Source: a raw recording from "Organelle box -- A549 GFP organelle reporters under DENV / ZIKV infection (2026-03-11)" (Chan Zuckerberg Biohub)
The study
Live A549 human lung adenocarcinoma cells, each well carrying one GFP-tagged organelle marker, are imaged in 3D every 6 h on a spinning-disk confocal, uninfected (two replicate wells) or infected with dengue or Zika virus. The collection allows organelle markers and cell appearance to be compared between conditions over time.

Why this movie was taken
It is one of 17 uninfected control fields for this marker (wells A5 and B5), alongside 9 dengue and 9 Zika fields; no virus was added here. Left: GFP-tagged EDC4, a marker for P-bodies, as a maximum projection that may not span the cells' whole depth, shown in grey with gamma 0.7 and fixed contrast; the brightest parts can saturate. Right: the same field in label-free phase reconstructed from brightfield, a single plane. Virtual-stain nucleus and membrane channels exist but are not shown. Scale 0.353 µm per pixel, each panel about 210 µm wide. Only 4 frames, at 0, 6, 12 and 18 h after the first, so cells can move, divide or detach unseen between frames. Bleaching, drift and focus are not corrected. The field was not chosen for any event, and may overlap others from the well.

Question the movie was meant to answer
In uninfected cells, how are the EDC4-GFP signal and the cells' number, shape and arrangement at each time point, and does anything change over 18 h?

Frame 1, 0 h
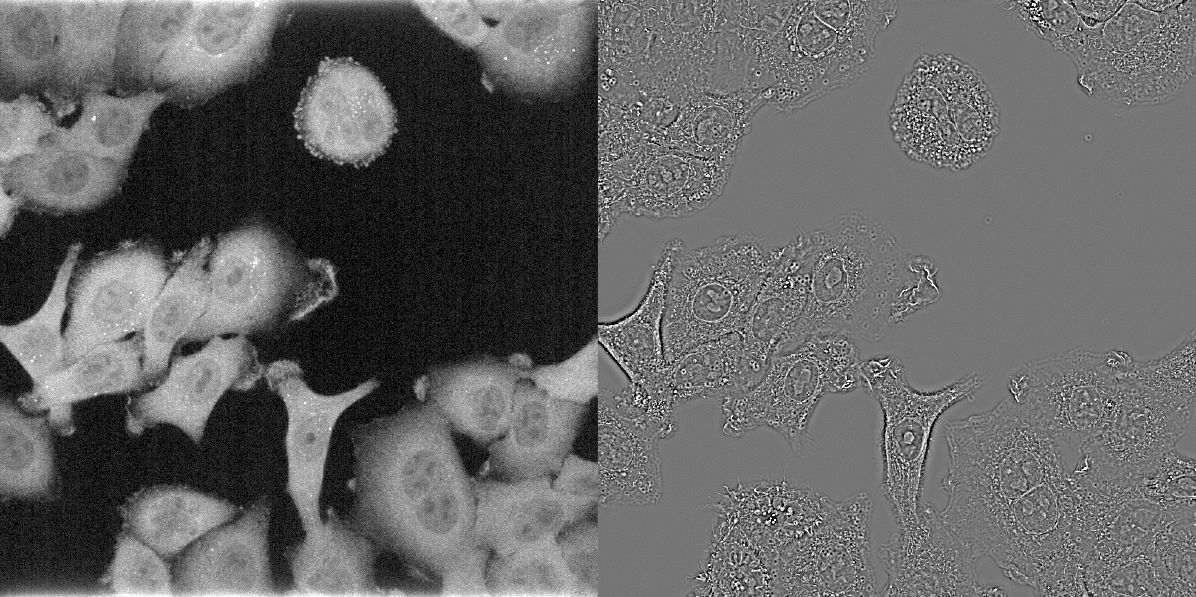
These A549 cells, epithelial cells from a lung adenocarcinoma, carry GFP-tagged EDC4, the scaffold that links the mRNA-decapping enzyme DCP2 to its partner DCP1 [PMC8984151]. From other work, EDC4 exchanges between a soluble cytoplasmic pool and P-bodies, condensates of untranslated mRNA and decay factors whose number follows the supply of such mRNA. Flaviviruses have been reported to disturb P-bodies, so this uninfected field asks how much the marker and the cells vary on their own over 18 h.

At the start, most of the signal is diffuse through the cytoplasm, with small puncta that are probably P-bodies. They vary from cell to cell: a broad cell in the central island and a cell in the upper-right island each hold a cluster beside the nucleus, while many neighbours show few or none. Nuclei are somewhat dimmer and nucleoli darker still, as expected for a mainly cytoplasmic protein, though autofluorescence may add to the haze.

About 33 cells, judged by their nuclei and including those cut by the field edge, form subconfluent islands covering about half the substrate. Most are flat and spread. Several margins carry folded ruffles, suggesting active actin-driven edges, and one spindly cell extends two arms into free space. A lone rounded cell, fringed with short protrusions and apparently holding more than one nucleus or a lobed one, may be poorly spread or recently divided; one frame cannot decide.

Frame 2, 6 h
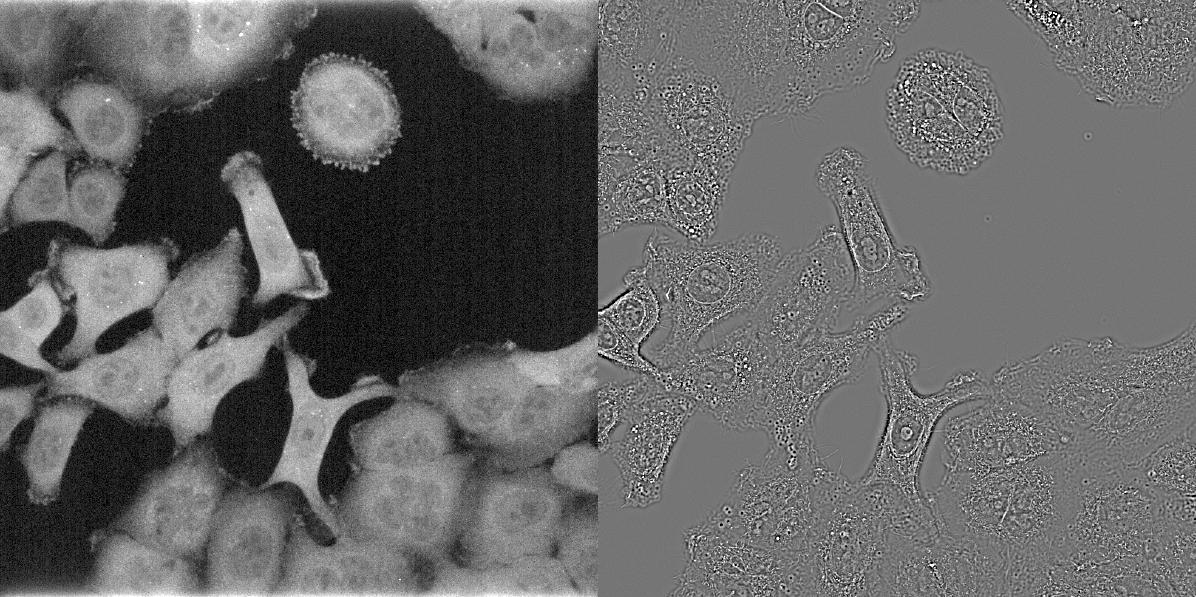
The central island loosens as its A549 cells rearrange, probably by actin-driven protrusion at some edges and myosin-driven contraction at others. Gaps have opened between neighbours, margins are concave between attachment points, and a narrow cell with ruffles at both ends now stands apart. It is probably the broad cell from 0 h, retracted and repolarised: it occupies the same flank, keeps a ruffle in nearly the same place and shows a similar single large nucleolus, though six hours went unseen. The three-armed cell stays nearby, while the lower islands have spread into some of the open substrate.

The population is also cycling. On the margin of the left island, where one larger cell lay at 0 h, two small cells with smaller nuclei now sit side by side, plausibly daughters of a division completed unseen.

EDC4 remains mostly diffuse, about 10% dimmer in the thicker cell regions, which bleaching or focus could cause. Sparse puncta are still visible in several cells, but the narrow cell keeps only a few and no perinuclear cluster, which could mean P-body turnover, movement out of the sampled depth or mistaken identity. The brighter haze in narrow cells may reflect thickness rather than more EDC4.

The lone round cell remains fringed and apparently multinucleate, so recent division now looks less likely than persistent poor spreading.

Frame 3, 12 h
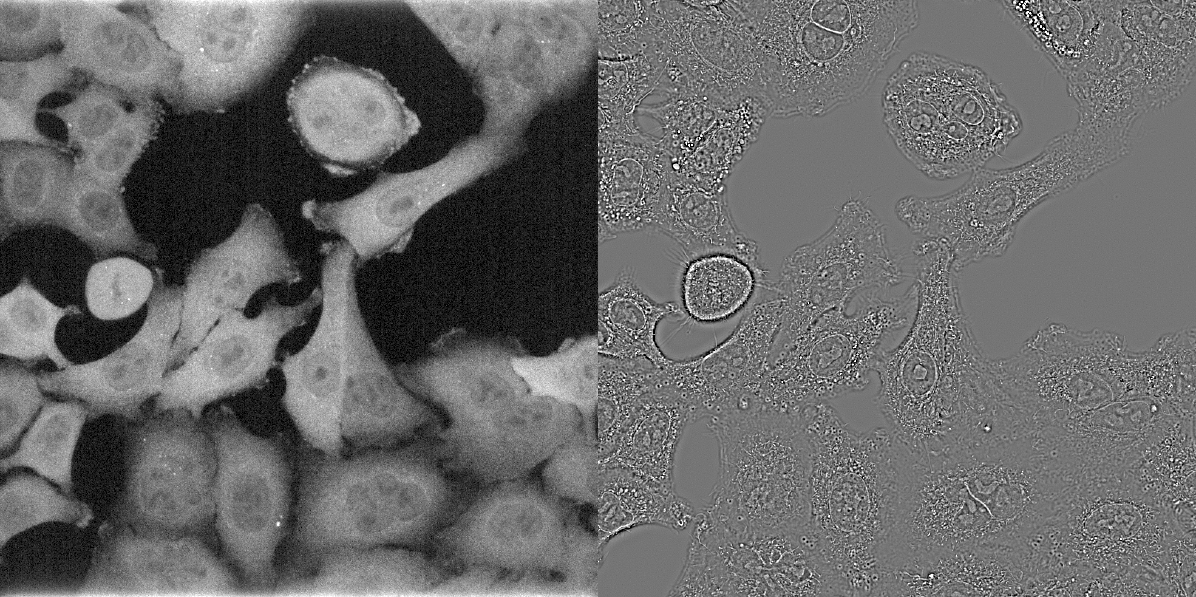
The A549 population is still cycling and moving. Beside the central island, one cell has rounded up for mitosis, trailing retraction fibres, and a dark bar across its middle with no nuclear outline is probably the metaphase plate excluding EDC4. It lies where a spread, bright cell sat at 6 h, probably the same cell. Three small bright puncta stand out in its cytoplasm. The related GW bodies change with the cell cycle, largest in late S and G2 and absent in G1 [PMC4356155], so these could be P-bodies not yet dissolved, though other aggregates are possible.

The three-armed cell, probably recognisable by its single compact nucleolus, has lost its side arm and become a wedge pressed against a flatter neighbour, while cells have filled much of the gap beside it. The narrow two-ended cell has left its place, and an elongated cell with a ruffled end now spans between the upper-right and central islands. It is probably that cell, since its neighbours can all be matched to others and it too has one large nucleolus; if so, its nucleus moved about 48 µm in 6 h, outward from the central island.

The lone cell is flattening along one side and losing much of its fringe. Three nuclear outlines, one smaller than the others, now support multinucleation, and it can evidently still spread. Elsewhere EDC4 remains mostly diffuse, and bright puncta are becoming fewer.

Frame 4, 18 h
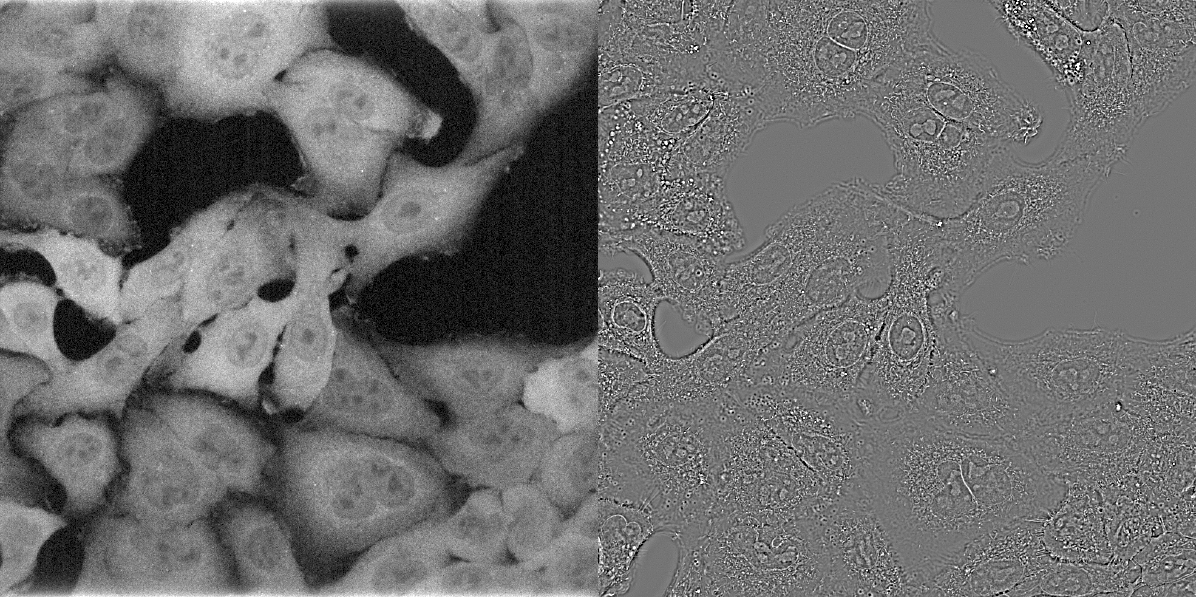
The A549 islands are joining into a more continuous sheet, now covering nearly three-quarters of the substrate, as one division apparently completes and loosely attached cells spread. The metaphase cell is gone, and near its place two adjacent spread cells, one brighter, are plausibly its daughters, re-adhered within six hours; the division itself went unseen. In the lower-right island, two small compact cells side by side may be another new pair.

The lone multinucleate cell has flattened and joined the upper island, keeping only a ruffled tuft at one corner, so it was poorly spread rather than dying. The elongated cell has fanned out toward open substrate and now meets the central island, where the single-nucleolus cell has a rounder body but still appears to send a broad process up to that contact. Small enclosed gaps remain where margins have met incompletely.

EDC4 stays mostly diffuse, with its haze steady since 6 h, but bright puncta are now the fewest of the movie. This could reflect less P-body material, or thinner, more crowded cells, bleaching or a focal change lowering their contrast. Other uninfected fields of this marker show the same thinning, so a fall in puncta would not by itself indicate infection, and neither would shape changes: infected cells need controls from the same time point.

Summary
EDC4 links mRNA-decapping factors. From other work, it exchanges between soluble cytoplasm and P-bodies, whose number follows the supply of untranslated mRNA. Here most EDC4-GFP stays diffuse, with sparse puncta that are probably P-bodies and become fewer, while the A549 cells rearrange around it. At 0 h, about 33 cells, some cut by the field edge, form separate islands with open substrate between them. By 6 h the central island has loosened: gaps open, margins become concave and narrow cells stand out, consistent with actin-driven protrusion and myosin-driven contraction; a left-island cell has plausibly divided. At 12 h one cell is rounded in mitosis, with a probable metaphase plate and retraction fibres, while an elongated cell, probably from the central island, spans toward the upper-right island. By 18 h the mitotic cell is gone, two adjacent spread cells are plausible daughters, and the islands have joined into a more continuous sheet with small gaps. A lone multinucleate cell, rounded and fringed at 0 and 6 h, begins spreading by 12 h and has joined the upper island by 18 h.

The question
The movie answers this partly. All four frames show mainly cytoplasmic EDC4-GFP with dimmer nuclei, darker nucleoli and sparse puncta. The diffuse signal in thicker cell regions falls about 10% by 6 h and then holds. Bright puncta decline: after matching brightness, detected spots number about 40, 28, 26 and 15, and at 12 and 18 h they no longer exceed the count expected from noise, although a few individual puncta remain clear. Three other uninfected fields, one from the same well and two from the other, show the same direction. Thinner cells, bleaching, focus and incomplete depth could cause this without any loss of P-bodies. Cell arrangement clearly changes: islands at 0 h, a loosened center at 6 h, bridging and mitosis at 12 h, and broader coverage at 18 h, with cells covering about 51, 56, 63 and 73% of the field. Individual cells shift among spread, narrow and rounded forms. Number probably rises, from about 33 to about 40 by nuclei, but movement across the field edge and overlapping margins prevent a firm count. No death is evident, though cells could have been lost unseen. A few fields cannot define the variation among controls.

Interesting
First, several cells appear multinucleate, including the lone cell, which shows three nuclear outlines by 12 h, an upper-island cell and a large lower-island cell with closely apposed nuclei. Similar cells recur in all frames, suggesting cytokinesis failure or fusion; deeply lobed nuclei are the alternative. I am fairly confident for the lone cell. Nuclear-envelope and membrane staining in 3D, then frequent imaging, would test this.

Second, the 12 h mitotic cell keeps three small puncta. Some P-bodies may persist in metaphase, but these could be other EDC4 aggregates or autofluorescence. My confidence is low; co-staining for DCP1A and DDX6, with an untagged control, would help.

Third, the lone cell spreads as the elongated cell comes near and ends up in contact with neighbours. Contact or deposited matrix could promote spreading, or slow attachment could simply have finished. This is a guess from one cell; comparing isolated and neighboured round cells every few minutes, with and without matrix coating, would test it.

